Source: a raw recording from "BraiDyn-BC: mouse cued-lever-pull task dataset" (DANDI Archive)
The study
Wide-field calcium imaging of the dorsal cortex in 25 mice over 15 sessions of learning to pull a lever with the right forelimb within 1 s of a tone, and hold it, for water. The collection asks how cortex-wide activity relates to movement and to behaviour change during learning.

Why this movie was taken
One recording of many, not chosen for its content; it may be uneventful. Awake head-fixed male VGluT1-Cre::Ai162 mouse VG1-GC#60, training day 4. GCaMP6s in excitatory neurons reports population activity, through intact skull. Olfactory bulbs top, visual cortex bottom, left hemisphere left. Left panel: blue-excited fluorescence, fixed contrast, motion-corrected. Right: blue minus violet dF/F against each pixel's 25th percentile in the clip, -2.9% (black) to +20.4% (white); some blood-flow signal may remain on vessels. Nine raw frames averaged per frame, about 0.3 s apart, 0-59.4 s; no scale. Tones (0.2 s): 3.9, 40.9 s (successful pulls; water 4.1, 41.1 s); 10.8, 16.5 s (missed). Longer pulls: 4.0-4.9, 5.2-6.0, 17.6-18.5, 21.3-22.2, 26.4-30.3, 41.0-42.6 s; brief ones also at 31-36 and 45-57 s. Licks: 4.0-6.0, 10.2-11.9, 15.4-17.0, 21.4-21.7, 26.5-26.7, 41.0-42.3, 53.7-53.9 s. Body movement (2 s means, session average 1) peaks at 3.0 in 10-12 and 16-18 s.

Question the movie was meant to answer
Does cortical activity change around tones, pulls, licks, water or body movement, where and when, and does it also change without them?

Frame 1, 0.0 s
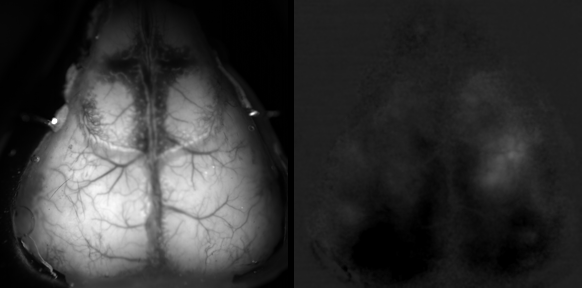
The dorsal cortex of an awake, head-fixed mouse lies under intact skull: olfactory bulbs in front, then motor, somatosensory and, at the back, retrosplenial and visual areas, with the large vessels drained toward the midline sinus. Excitatory neurons carry GCaMP6s, which brightens when spiking raises their calcium. Each pixel pools many cell bodies and neuropil, and the indicator's slow decay smears brief bursts over about a second. Limb movement and touch are largely represented in the opposite hemisphere, so right-forelimb pulls should engage left sensorimotor cortex, although in other mice licking and body movement recruit both sides widely. The recording tests whether tones, pulls, licks, water and movement change this activity, and whether it changes without them.

Now, almost 4 s before the first tone and with no listed pull or lick, the cortex is mostly quiet but not uniform. Excitatory neurons in right somatosensory cortex, lateral to and just behind bregma, are moderately active, with a fainter patch in right frontal motor cortex and little on the left. Visual cortex sits below its own baseline, most clearly on the left. The asymmetry could reflect spontaneous activity or unlisted left-sided movement or touch; a single frame cannot tell which.

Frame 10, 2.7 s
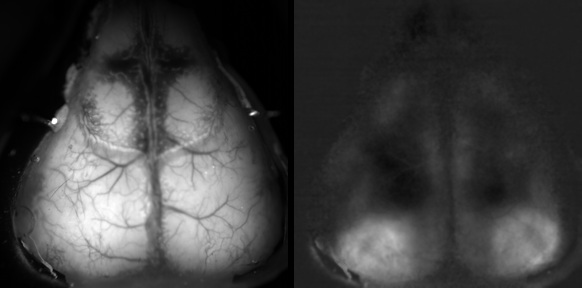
Excitatory neurons in the visual cortex of both hemispheres fire in two synchronized bouts, with no tone, listed pull or lick and with little body movement (0.4 of the session average). Visual areas climb from below baseline to bright by 0.6 s, fade by 1.2 s, dip again around 1.5-1.8 s and are brighter still at 2.4-2.7 s. The earlier visual low now looks like one trough of a fluctuation lasting about two seconds.

Somatosensory cortex changes largely in the opposite direction. The right-sided patch dips at 0.3-0.6 s as the first visual bout arises, recovers to its starting strength or more at 1.2-1.5 s between the bouts, then falls away as the second develops. Medial-posterior sensorimotor territory drops below baseline on both sides, more on the left. Faint strips beside the midline, probably retrosplenial and medial motor cortex, stay mildly active.

Shared thalamic or callosal drive during quiet wakefulness could pair the two visual cortices; eye movements or an unlisted light change could too. Residual blood-flow signal is less likely to explain such rapid, area-shaped swings. Cortical activity therefore already changes strongly without any listed task event.

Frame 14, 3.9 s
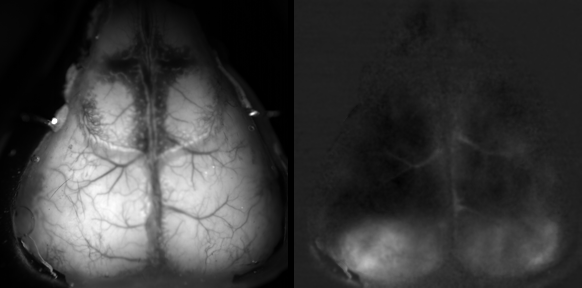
Visual cortex stays active in both hemispheres while sensorimotor cortex falls quieter, so the cortex reaches the first tone in a strongly divided state. The visual bout persists through 3.9 s and extends toward the medial visual border, dimming more on the right than on the left. It outlasts the first bout, so the two-second fluctuation I suggested is not a regular rhythm. Slow GCaMP6s decay may prolong it, but renewed or continuing firing is probably needed.

Frontal and somatosensory excitatory neurons lose their remaining patches by 3.3 s and sit lowest around 3.6 s, especially on the left; the midline strips fade too. This could be a lull in firing during stillness, with some blood-flow contribution.

At 3.9 s sensorimotor cortex lifts only marginally, with no clear tone or pull-preparation response, though this frame barely reaches the tone. The large veins and sinus edge brighten, more likely from residual blood signal or slight brain movement than from neurons.

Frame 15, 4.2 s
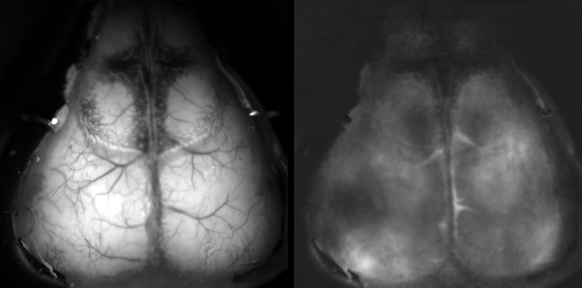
Within about 0.3 s of the tone, the cortex swings from its visual-dominated state to broad activation of both hemispheres, as the mouse pulls, licks and receives water. Excitatory neurons in frontal and somatosensory cortex rise together from their lowest level. The rise is strongest in right somatosensory cortex behind bregma and in the lateral sensorimotor strip beside it, and weaker in the matching left areas. Medial frontal motor patches on both sides and left posterolateral somatosensory cortex lag behind.

A right-forelimb pull alone should favour the left hemisphere, so this pattern fits licking, posture or arousal recruiting both sides. With tone, pull, licks and water so close together, their contributions cannot be separated.

Left visual cortex dims centrally, keeping a bright posterolateral part, so its bout is probably ending as sensorimotor firing begins. Sharper vessel and sinus edges, and a slight lift beyond the cortex, suggest brain movement or residual blood signal adds to the widespread rise.

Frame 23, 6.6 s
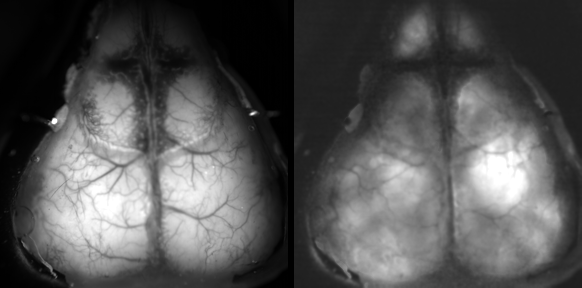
Sensorimotor cortex stays active in both hemispheres throughout the pulls and licking, and right somatosensory cortex surges further just after they end. From 4.5 to 5.4 s, compact somatosensory patches on both sides are bright while visual cortex quiets, the left reaching its low around 5.7 s. This confirms the end of the visual bout and reverses the state before the tone. Frontal motor cortex and the left anterolateral somatosensory focus peak in this phase, at about 5 s.

By 6.3 s, just after the listed pull and licks stop, right somatosensory cortex climbs from about 15 to 19% and right frontal motor cortex joins it, while the left patches barely change. Slow GCaMP6s decay cannot produce a new increase, so these neurons are probably firing again. Body movement is still well above its session average (1.7), so left-limb or postural adjustment is plausible. The largest step is further back: posterolateral cortex on both sides rises from about 3-5% to 12-13%, and visual cortex recovers with it by 6.6 s.

The olfactory bulbs brighten steadily from about 4.8 s, more on the left, possibly reflecting sniffing. The sinus-edge signal fades as the surge grows, making brain movement a poor explanation for it; delayed blood-volume changes may still contribute to the broader rise.

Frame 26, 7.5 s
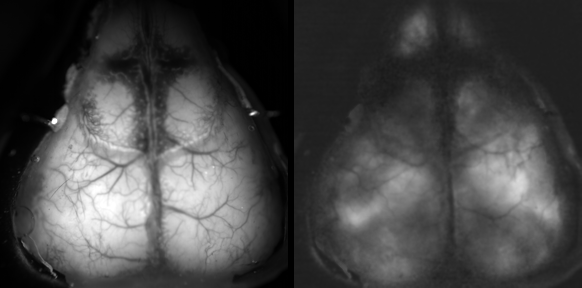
The surge in right somatosensory cortex dies away over about a second, while posterolateral patches on both sides stay active, so the one-sided response gives way to a more symmetrical pattern. Excitatory neurons in the right patch dim steadily from 6.6 s, from about 19 to 12%, starting in its anterior and central part; the rate fits slow GCaMP6s decay after firing has largely dropped. Frontal motor cortex fades too, remaining higher on the right, and visual cortex loses its recovery on both sides.

Left posterolateral cortex instead holds its level to about 7.2 s against this general decline, so it stands out as an oblique band, with a matching lateral patch on the right declining only slowly. Continued or renewed firing is probably needed there. The position suggests posterior barrel cortex or its border, so whisking is a plausible but unmeasured cause. The olfactory bulbs also fade, more slowly on the left.

No tone, pull or lick is listed here, but body movement averages 1.7 times the session mean over 6-8 s. This redistribution may therefore follow posture or limb movement and cannot be called spontaneous, though falling blood volume may exaggerate the overall dimming.

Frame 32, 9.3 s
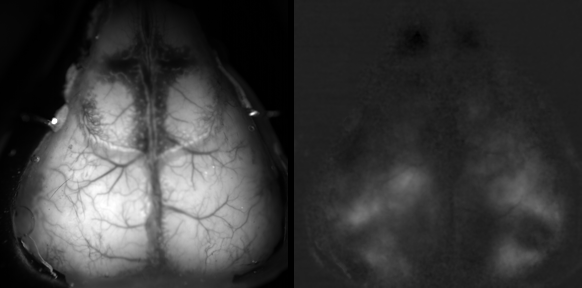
Cortical activity contracts over this interval from a broad sensorimotor state to a sparser posterior pattern, with no listed tone, pull or lick. Frontal motor neurons go quiet first, the left reaching its low around 8.1-8.4 s, while right somatosensory cortex fades over about 1.5 s, as expected if firing has dropped and GCaMP6s is clearing.

The oblique left band outlasts them, probably through continued firing. By 9.3 s its medial end matches or exceeds the fading lateral end. That reach toward trunk or posterior parietal territory makes whisking alone a weaker explanation than I suggested; posture or spontaneous association-area activity could contribute. A lateral patch on the right persists too.

Visual cortex fires again but unevenly: a right posterior patch rises by 8.1-8.4 s, the left follows from its low at 8.1 s, and a right lateral area falls quiet. The olfactory bulbs drop below baseline by 9.0 s, perhaps from reduced sniffing drive, though blood volume may contribute.

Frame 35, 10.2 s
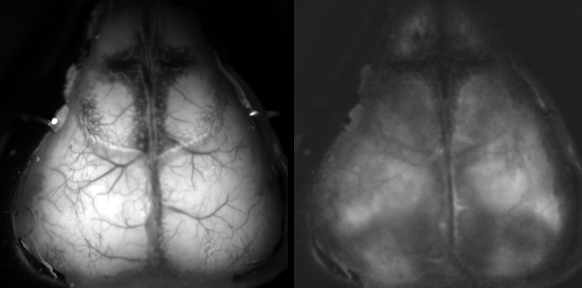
Sensorimotor cortex in both hemispheres switches on again within about 0.6 s, before the 10.8 s tone, so this activation cannot be a response to it. At 9.6 s excitatory neurons in right lateral somatosensory cortex strengthen and right frontal cortex lifts slightly. By 9.9 s frontal and somatosensory areas on both sides have joined, and by 10.2 s right somatosensory cortex is strongest. The rise begins at or slightly before the first listed licks and the 10-12 s movement peak, which fits movement initiation or an arousal surge; 2 s movement averages cannot settle which came first.

The left posterolateral band is absorbed into this wider response, while visual cortex rises less and the right lateral visual area stays relatively low. The olfactory bulbs swing from below to above baseline, perhaps with renewed sniffing. Sharp sinus edges and brighter tissue outside the cortex at 10.2 s indicate brain movement, so part of the uniform lift may not be neuronal; the compact somatosensory patches probably are.

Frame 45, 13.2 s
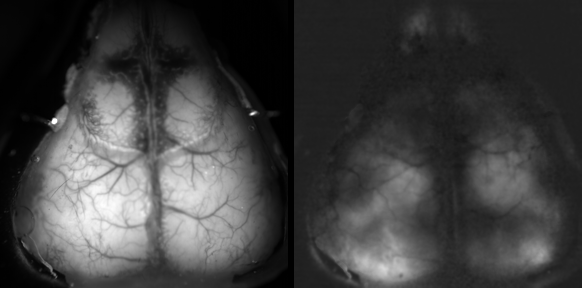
Limb and trunk somatosensory cortex probably drives this response, which peaks during licking and strong body movement although no pull is listed. Excitatory neurons in the compact right patch behind bregma are already much brighter by 10.8 s, as the tone begins, and reach the top of the display range at 11.1 s. Right medial frontal cortex rises with them, and the left patch is weaker. A tone contribution to the last step cannot be excluded, but the response began before it. The territory fits body and limb feedback better than licking alone, since mouth areas lie further lateral.

The two sides become nearly equal by 12.3 s as the right fades, then sensorimotor signal falls sharply by 13.2 s, after licking and the movement peak. Falling firing, GCaMP6s decay and perhaps delayed blood-volume change could combine here.

Visual cortex does not simply oppose this state: the right is low at the peak (3-4%), but the left stays active through it (8-9%). Both sides then brighten at 12.3-12.6 s while the somatosensory patches are still bright, before those collapse. Sinus edges flare at 11.1-11.7 s, supporting brain movement, but that cannot explain the sustained compact patches.

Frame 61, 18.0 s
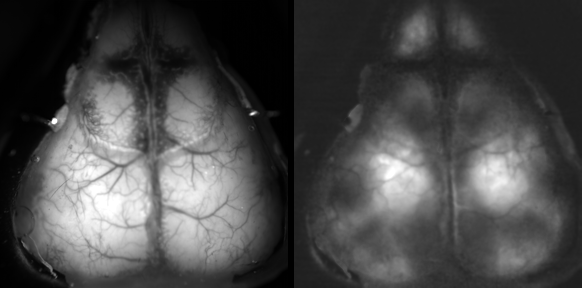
Sensorimotor cortex first falls nearly silent, then re-engages around licking onset and peaks during the pull. By 14.7 s excitatory neurons in both somatosensory areas are near baseline, and a small focus within the right patch drops below it. This is probably a local lull in firing, though delayed blood-volume change could contribute.

By 15.6 s, just after the listed licks begin, frontal and somatosensory areas rise on both sides, with the right focus lagging. This recruitment precedes the 16.5 s tone, so it better fits licking, movement or arousal. Further growth by 17.1 s, before the pull, could include a tone contribution. Right posterolateral visual cortex stays active throughout the lull and then climbs with the sensorimotor rise, to its highest level so far at 16.2 s (about 14%, twice the left). The visual and sensorimotor states are therefore not mutually exclusive.

At 18.0 s, during the pull, the left patch matches the right and is brightest anterolaterally, towards expected forelimb territory, where it exceeds the mirror position on the right by about 5%. Feedback from the right forelimb plausibly adds to the bilateral body-movement response, while visual signal weakens. The olfactory bulbs also recover, perhaps with sniffing; sharp sinus edges mean brain motion may contaminate the broader rise.

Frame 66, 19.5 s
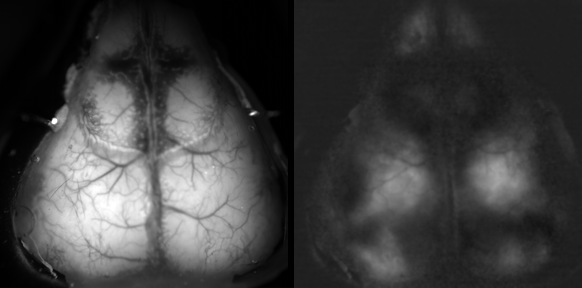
Sensorimotor cortex winds down as the pull ends at 18.5 s, and the two hemispheres lose activity in different ways. Excitatory neurons in the left anterolateral focus, the presumed right-forelimb territory, fade fastest, from about 18.3 s to roughly a third of their peak by 19.5 s. The right somatosensory patch and the left medial patch decline over the same period but keep more than half, so the right is the brighter side by 19.5 s. Faster loss of the left focus fits withdrawal of forelimb drive, though this is a single pull. The persistent bilateral core could be slowly clearing GCaMP6s plus continued postural or limb feedback, since body movement stays above average.

Frontal motor patches fall close to baseline by 19.5 s, again quieting before somatosensory cortex. The oblique left posterolateral band re-emerges around 18.6-19.2 s, then dims.

Left posterior visual cortex holds or strengthens slightly against this decline, while its right counterpart weakens and tissue just anterior to it goes quiet. Such local differences argue for neuronal changes on top of any global blood-volume fall. The olfactory bulbs fade late, perhaps with less sniffing. Sinus edges soften by 18.6 s, so lessening brain motion may exaggerate only the early dimming.

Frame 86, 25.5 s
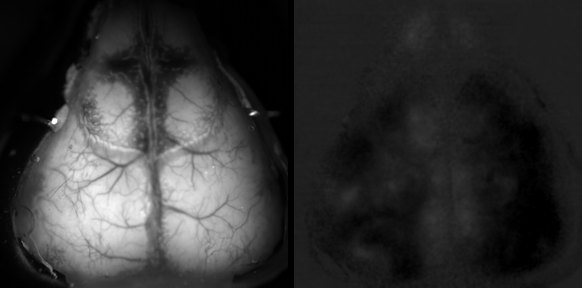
Sensorimotor cortex is recruited again around an untoned pull and brief licking, so this bilateral response does not need the tone. Excitatory neurons in the somatosensory patches are almost quiet at 20.4 s, while visual cortex stays active around small low foci, more strongly on the left. By 21.6 s, during the pull, frontal and somatosensory areas rise on both sides; flared sinus edges mean brain motion inflates that widespread lift. The patches peak at 21.9-22.2 s, while the lever is still held. The left anterolateral focus is about a third stronger than its mirror on the right (13.6 against 10%), as right-forelimb drive would predict, on top of a bilateral trunk, limb or postural response.

By 23.4 s the patches have mostly faded, consistent with reduced firing and GCaMP6s clearance, while left visual cortex rises and the retrosplenial strips dip. At 24.3-24.9 s somatosensory cortex rebounds weakly, soon led by the left anterolateral focus (about 4%, against 1% on the right), with no tone, pull or lick and little body movement. This focus can therefore activate without a recorded pull, perhaps through small limb movement or internal drive.

By 25.5 s lateral cortex lies below baseline, especially on the right, but the midline strips have recovered slightly; delayed blood-volume change may deepen the lateral low. The olfactory bulbs stay raised until about 24.6 s, perhaps through sniffing.

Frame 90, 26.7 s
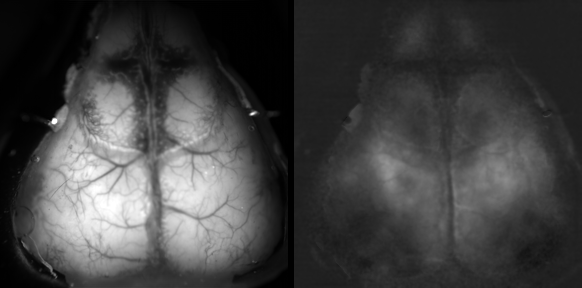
Retrosplenial cortex becomes active on both sides before the untoned pull at 26.4 s, then sensorimotor cortex takes over as pulling and licking begin. Paired midline strips, widening toward the back, brighten by 25.8 s and persist through 26.1 s while lateral cortex stays low. Their firing could reflect an internal state change or movement preparation. However, the midline strips faded before the 4.0 s pull, so this is not a consistent prelude here.

By 26.4 s excitatory neurons in somatosensory cortex start to rise, slightly more clearly in the left anterolateral focus. At 26.7 s both sides are active; the left focus is compact and brightest, while the right response is broader. The left focus again fits right-forelimb drive, added to bilateral licking or postural activity. Lateral visual cortex stays comparatively low, and the olfactory bulbs brighten again. Sharper sinus edges and lifted tissue outside the cortex mean brain movement probably inflates the wider rise.

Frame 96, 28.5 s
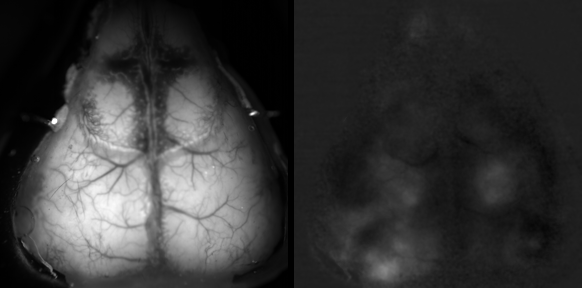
Sensorimotor cortex responds mainly to the start of this pull: its activity collapses while the lever is still held, so sustained holding does not keep these neurons equally active. Body movement also falls from slightly above average over 26-28 s to almost none (0.1) over 28-30 s, so the collapse fits a still animal as well as a change in lever coding. The somatosensory patches peak at 27.0-27.3 s, after the sinus-edge flare has gone, which supports real firing.

The left anterolateral focus, the presumed right-forelimb territory, fades somewhat faster than the rounded medial patches. The mirror position on the right fades just as quickly, so the early loss is bilateral rather than a right-forelimb signature. By 28.5 s the left remnant is medial and roughly mirrors the right, perhaps reflecting hindlimb or trunk posture plus GCaMP6s clearance. Early loss of the left focus therefore need not mean the pull has ended, weakening my reading of the 18 s pull.

Frontal motor and lateral cortex drop below baseline by 27.9-28.2 s, through reduced firing and possibly delayed blood-volume change. Left visual cortex instead activates from 27.3 s around a low centre, and its posterior focus outlasts the general decline; the right gains only a small focus. This argues for a local neuronal source. The olfactory bulbs peak at 27.3-27.6 s, then fade, possibly following sniffing.

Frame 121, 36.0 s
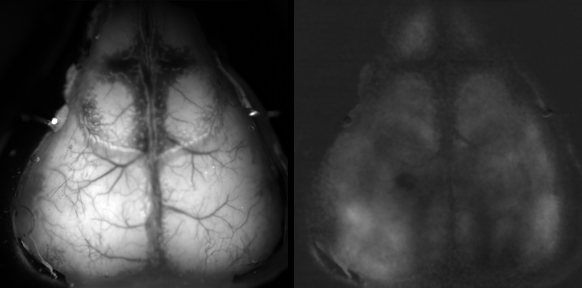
Sensorimotor cortex stays nearly silent while the mouse holds the lever almost motionless, flickers on around release, sinks into a deep bilateral lull and then re-engages. Visual cortex meanwhile fires in separate bouts. It is active on both sides at 28.8 s, during the hold, and again at 30.9 s; at 33.3 s the left is about twice the right, and at 35.1 s the left fires alone.

At 29.1-29.7 s excitatory neurons in anterolateral frontal cortex activate on both sides as the somatosensory patches fade. This could reflect preparation for release or orofacial movement, but no licks are listed. Around release at 30.3 s frontal and somatosensory areas rise by about 3%. A brief pull at 31.1 s is followed by a similarly small, left-weighted rise at 31.2-31.5 s, so a brief pull need not recruit these areas strongly. They are lowest at 31.8-33.6 s, with the midline strips spared. The sharp somatosensory-visual border favours neuronal differences, though delayed blood-volume change may deepen the low. A weak rise at 33.9-34.2 s matches no listed event.

From 35.1 s, half a second before the next brief pull at 35.6 s, the midline strips, medial frontal cortex and left visual cortex lead a broader activation. By 36.0 s, as another pull begins, it is strongest posterolaterally, and the olfactory bulbs are bright. A small left medial somatosensory focus stays low, unlike the longer-pull responses.

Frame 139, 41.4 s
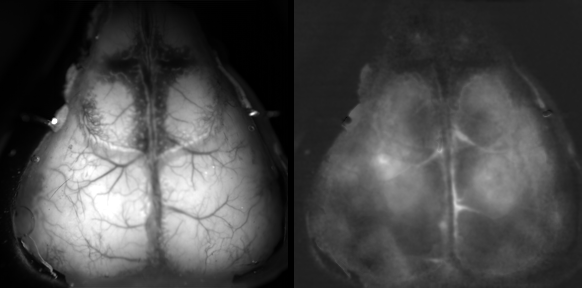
The cortex first finishes its re-engagement, then winds down to an almost uniform quiet state before sensorimotor areas switch on within half a second of the tone, as the mouse pulls, licks and gets water. Activity peaks at 36.3 s, just after the brief 36.0-36.2 s pull, but mainly in posterolateral cortex (about 12% left, 9% right) rather than the somatosensory patches (3-6%), unlike the longer pulls. After a smaller rise at 37.5 s, matched posterolateral foci outlast the rest: visual cortex behind them drops by 37.8 s and somatosensory cortex by 38.7 s, so they need local, probably shared, drive. Retrosplenial strips rise weakly at 39.0-39.6 s but fade by 40.5 s, again an inconsistent prelude to pulling.

By 41.1 s excitatory neurons in the left anterolateral focus already lead, and at 41.4 s they are brightest, beside a broader right patch. This recurrence strengthens the right-forelimb reading, though the 4 s pull lacked this dominance. Flared sinus edges and veins mean brain movement inflates the wider lift. The olfactory bulbs stay low.

Both successful tones met quiet sensorimotor cortex, one with visual activity and one without, whereas both missed tones met ongoing activity; four trials cannot establish a rule.

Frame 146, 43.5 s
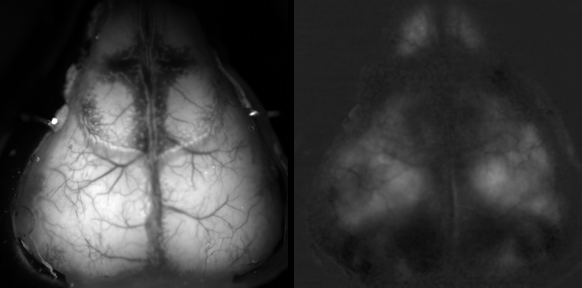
The response to the rewarded pull moves from a left-sided forelimb focus to a broad, bilateral somatosensory state. Excitatory neurons in the left anterolateral focus stay near their peak (about 16%) from 41.7 to 42.3 s, through the hold and the licking, and weaken from 42.6 s as the lever is released. In the long untoned pull the focus faded while the lever was still held and the body nearly still, so its level does not follow lever holding alone; here licking and body movement continue. The rounded medial patches on both sides grow until about 42.6 s, just after licking stops, after the sinus-edge flare has mostly gone, so brain movement cannot explain them. Trunk or hindlimb posture is a plausible source.

Frontal motor cortex then fades to near baseline by 43.5 s, ahead of somatosensory cortex again. Posterolateral bands emerge on both sides by 42.9 s, perhaps with whisking, and fade about as fast as the patches; right anterolateral cortex declines more slowly, probably through continued firing. Visual cortex sinks below baseline behind a sharp border, except for a small right posterior focus. The olfactory bulbs surge from 42.0 to 42.9 s, perhaps with sniffing after reward, then decline; delayed blood-volume change may deepen the later dimming.

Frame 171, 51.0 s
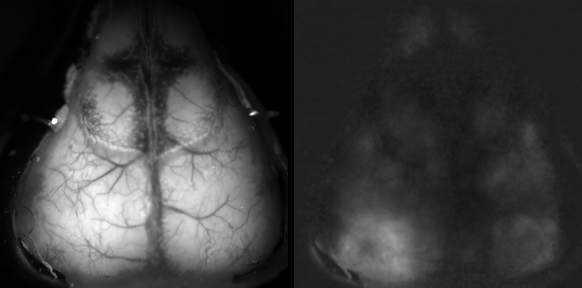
Sensorimotor cortex switches on and off twice more in both hemispheres, each time with a brief untoned pull and without licking, so neither tone nor licking is needed. Excitatory neurons in the somatosensory patches fade by 44.7 s, jump by 45.3 s with the 45.1-45.3 s pull and peak at 45.6 s. They sink through 46.5-48.9 s, jump again at 49.2 s with the 49.0-49.6 s pull and peak at 49.8 s, with frontal motor cortex joining both times. The first bout is somewhat stronger on the right and the second nearly equal, so posture or arousal accompanying the pull must add to any right-forelimb drive. By 51.0 s most of this has collapsed, as expected if firing stops and GCaMP6s clears.

Visual cortex fires one hemisphere at a time. The right posterolateral area lights up by 47.4 s while the left lies below baseline; by 51.0 s the left dominates, around a low centre. Shared drive, conjugate eye movements or a light change, which I suggested for the paired bouts, therefore cannot easily explain these; local or one-sided input is more likely.

The olfactory bulbs rise with both sensorimotor bouts, perhaps through sniffing. Slight brain movement accompanies the 49 s pull, but not the visual bouts, and cannot create these area-shaped patterns.

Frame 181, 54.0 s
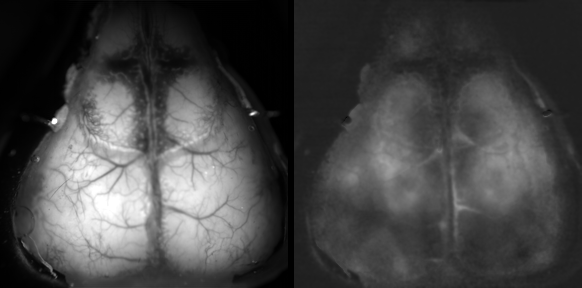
Anterolateral frontal cortex now activates separately from somatosensory cortex. By 51.6 s excitatory neurons in matching oblique frontal bands fire on both sides, while somatosensory cortex falls below baseline, with a particularly low left focus. The bands persist for about two seconds, dim by 53.4 s without disappearing, and are taken up into the wider rise as a pull (53.6-54.3 s) and licks (53.7-53.9 s) begin. In other mice anterior lateral motor cortex is needed to plan and start directional licking (PMC10620095), so preparation is possible. Similar bands at 29 s came without licks, however, leaving untracked orofacial movement or internal drive as alternatives.

Left visual cortex fires in two bouts, peaking at 51.3 s (about 11%) and 52.8 s (5-7%), while the right stays near 2.5%; the sides are equal only as the left fades between them. Local drive therefore still dominates. Visual signal wanes by 53.4 s, when lateral cortex is deeply quiet, especially on the right, and the retrosplenial strips are spared.

By 54.0 s, during the pull and just after licking, sensorimotor cortex is on bilaterally, brightest in the left anterolateral focus and a separate lateral patch, consistent with right-forelimb drive added to a bilateral response. Visual cortex rises less. Flared sinus edges mean brain movement inflates the broad lift.

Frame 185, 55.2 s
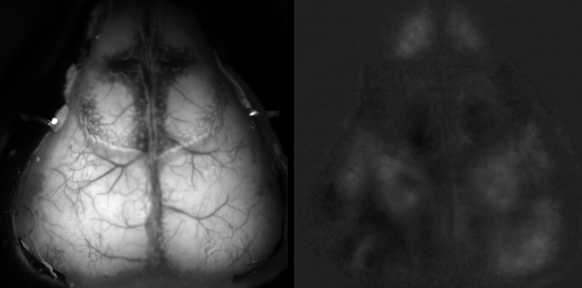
Sensorimotor cortex responds briefly to the pull and licks, then shuts down from front to back. Excitatory neurons in both somatosensory patches peak at about 54.3 s, as the 53.6-54.3 s pull ends and the sinus-edge flare subsides, with the left anterolateral focus still brightest, as expected if the right forelimb drives it. Frontal cortex fades first, nears baseline by 54.9 s and dips below it medially by 55.2 s, more on the left. This drop is fast for GCaMP6s clearance alone, so subsiding brain movement or blood-volume change probably adds to it. A second, very brief pull at 55.0 s does not interrupt the decline, so lever movement by itself need not recruit these areas.

The left somatosensory patch dims into a ring around a low centre, while the right stays fuller, suggesting neighbouring body-part territories stop firing at different times.

Right posterolateral visual cortex instead remains active as the left falls below baseline except for a narrow strip, reversing the imbalance at 51.0 s and again favouring local drive. The olfactory bulbs brighten by 54.6 s and stay high against the cortical decline, perhaps through sniffing, so the dimming is not uniform across the brain.

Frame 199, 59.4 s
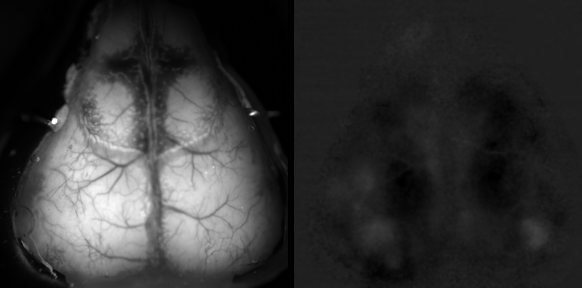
With no tone or lick listed, the cortex cycles through one more weak sensorimotor bout and ends in a patchy quiet state. Sensorimotor cortex is nearly silent by 55.8 s, then excitatory neurons in somatosensory, medial frontal and midline areas become active on both sides at 56.7 s, as a very brief pull is recorded, while visual cortex is low. The response is only about 3% and nearly equal on the two sides, and body movement is low, so this pull recruits little of the state seen with longer pulls. The left ring around a low centre recurs, supporting a local territory that fires less.

By 57.9 s the pattern reverses: somatosensory cortex drops deeply below baseline as visual cortex, anterolateral frontal patches and the olfactory bulbs become active, with visual cortex peaking on both sides at 58.2 s. This repeats the frontal-visual pairing near 51.6 s without pulls or licks following, making movement preparation a weaker explanation; sniffing or internal drive remain possible. Delayed blood-volume change may deepen the low.

Retrosplenial cortex rises with the visual bout, peaks at 58.2-58.5 s, then fades with no pull listed before the clip ends. At 59.4 s two small, roughly mirrored lateral visual foci appear, probably from shared local drive.

